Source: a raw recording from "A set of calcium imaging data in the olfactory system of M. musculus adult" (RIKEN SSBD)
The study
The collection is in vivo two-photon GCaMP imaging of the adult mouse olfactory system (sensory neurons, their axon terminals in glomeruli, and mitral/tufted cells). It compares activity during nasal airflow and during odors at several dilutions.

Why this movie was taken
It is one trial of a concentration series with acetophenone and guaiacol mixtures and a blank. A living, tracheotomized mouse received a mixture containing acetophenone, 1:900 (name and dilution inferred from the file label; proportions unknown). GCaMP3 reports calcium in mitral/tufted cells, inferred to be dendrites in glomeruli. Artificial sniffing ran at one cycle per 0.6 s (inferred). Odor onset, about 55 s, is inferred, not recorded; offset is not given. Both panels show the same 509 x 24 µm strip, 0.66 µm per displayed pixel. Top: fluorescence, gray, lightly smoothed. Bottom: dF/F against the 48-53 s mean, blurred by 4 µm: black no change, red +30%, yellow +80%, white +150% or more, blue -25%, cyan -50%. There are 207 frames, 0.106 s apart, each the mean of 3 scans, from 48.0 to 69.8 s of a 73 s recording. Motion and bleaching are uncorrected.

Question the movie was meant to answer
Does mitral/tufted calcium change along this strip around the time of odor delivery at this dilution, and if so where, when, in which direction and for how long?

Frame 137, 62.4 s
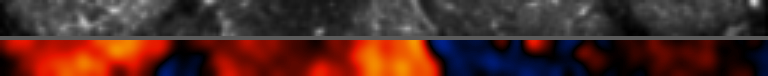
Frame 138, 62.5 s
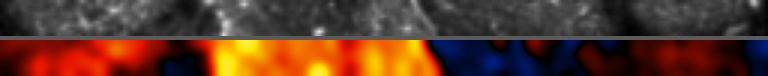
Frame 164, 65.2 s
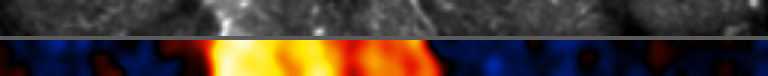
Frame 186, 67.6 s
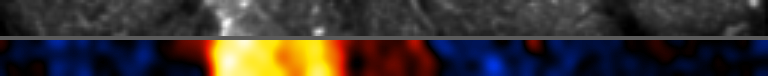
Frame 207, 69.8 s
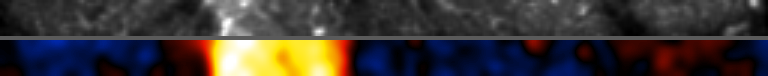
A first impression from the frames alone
Sniff-locked tufts become tonic: after odor the neighbour holds raised calcium with almost no sniff ripple. Seen: from about 63 to 69 s the neighbour declines smoothly from about +65% to baseline with about 1-2% ripple. The tufts beside it swing by about 20% either side with each sniff in the same frames. During the first response the neighbour itself swung by about 15% either side. Its fall is far slower than the 0.25-0.3 s decay when central input stopped at 61.3 s, so indicator decay does not explain it. Inference: its drive lost airflow pacing. Odor retained in the mucus, prolonged receptor transduction, persistent depolarization of the tufts, or glutamate or neuromodulator spillover could each do this. The change from phasic to tonic within one territory is the unusual part.

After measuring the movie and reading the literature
Glomerulus stays active but stops following each sniff
After an odor ends, one cluster of smell-processing nerve endings in a mouse stays active for a few seconds but almost stops pulsing with each artificial sniff, while its immediate neighbor keeps pulsing strongly.

The deciding tests, receptor-terminal or glutamate imaging and stopping the sniff, cannot be run on these files; the mechanism is untested.

Seen: mitral and tufted dendrites in this glomerulus brighten slightly with each artificial sniff before odor (ripple 0.120 of baseline fluorescence) and strongly during it (0.300). After odor the tissue stays bright, 1.06 above baseline from 62.9 to 66.5 s, but its ripple is 0.014, near the 0.008 off-frequency floor. The adjoining left-central tufts keep about 0.54 on the same sniffs. The reader's observation holds, with two corrections: ripple recovers to about 5% after 66.7 s, and the tail is a rebound from 0.68 at 61.76 s to 1.34 at 63.13 s, not a continuous slow fall.

Count: the neighbor is raised with below-baseline ripple in 7 of 9 raised post-odor windows, across 4 of 4 odor trials; the blank is never raised. Elsewhere 0 of 16 raised windows show it. The claim is therefore about this one glomerulus in one mouse. It is near zero only in the main movie; in Gua8100 and Acp2700 one window each carries it, with ripple about 37-52% of baseline. In Gua300 ripple first returns above baseline and drops only after 66 s.

Each frame averages three scans and is lightly smoothed, but the same averaging passes the neighbor's baseline ripple, and an added 0.12 sine is recovered. Small blocks lose ripple too, the color panel agrees, and removing up to 10% left-central bleed leaves at most 0.035. Saturation, repeats and motion fail. Indicator saturation fails: this glomerulus ripples at 0.228 at a lower level in Gua8100 odor.

Inferred: sniff-paced receptor input is transiently reduced while slow unpaced excitation persists (about 45%). Against this, Gua300's delayed loss is not predicted, and several suppressed territories also lose ripple, which inhibition could explain. A tuft plateau with presynaptic inhibition fits equally well. Cancellation by sniff-locked inhibition has an inverted residual in two trials but not Acp2700.

The source paper was not found; the record has no text, and the file label suggests this trial may be plotted there. The nearest paper opened, PMC8059884, already reports tonic, respiration-uncoupled glutamate and slow return after odor; PMC13066794 reports post-odor glomerular activity. What remains is the switch within one glomerulus and trial to below-baseline ripple: a new case of a known kind.

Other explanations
(1) Tuft plateau, spillover or neuromodulation supplies the level, with sensory input presynaptically inhibited: fits equally well; 27%.
(2) Cancellation: sniff-locked input persists but sniff-locked lateral inhibition, for example from LC, cancels it. For: residual ripple is roughly inverted relative to LC in parts of the Acp900 and Gua8100 tails (about 130-175 degrees). Against: Acp2700 residual is -25 to -80 degrees; LC and NB pulse together in odor. 20%.
(3) Indicator saturation: against, Gua8100 NB in odor has level 0.91 and ripple 0.228, while the Acp900 tail has 1.24 and 0.039; 2%.
(4) Sniffing stopped: against, LC regular; below 1%.
(5) Motion, focus, averaging, gray-scale handling or bleed: checks against; subtracting 0-10% of LC leaves Acp900 NB post ripple at 0.014-0.035 against 0.120 baseline; 4%.
(6) Slow indicator decay alone: against, level rises before falling; 1%.

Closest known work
Nearest, opened in passages: PMC8059884, glutamate imaging on mitral/tufted dendrites: tonic, non-respiratory increases during odor in awake mice, the same glomerulus coupled for one odor and uncoupled for another, and prolonged increases that return slowly after odor offset. Left as new: the switch within one glomerulus and trial, from pulsed in odor to unpulsed after it, below pre-odor ripple, in calcium.
PMC13066794 (passages): odor-specific post-odor activity in mouse mitral/tufted glomerular dendrites; sniff ripple not addressed in passages read.
PMC3027679 (passages): airflow synchronizes some mitral/tufted cells and not others; no post-odor tail seen.
PMC3610170 (passages): sniff-locked mitral/tufted calcium in anesthetized mice; no such tail seen.
PMC7378796, PMC4672005, PMC4585128: passages opened, nothing matching.
Matsumoto 2009 (odor-induced persistent discharge of mitral cells): seen only in a reference list, not opened.

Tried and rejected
Saturation and duplicate frames; desynchronized subregions cancelling in the mean (6-px block ripple falls 0.126 to 0.022); noise floor; motion; injected 0.12 ripple, recovered at 0.106-0.134; indicator saturation; second readout from the color panel and LC bleed removal. Rejected as general claims: 'raised calcium abolishes ripple after odor' (0 of 16 raised windows in other territories) and 'residual ripple is always inverted'. Ten paper searches were used.

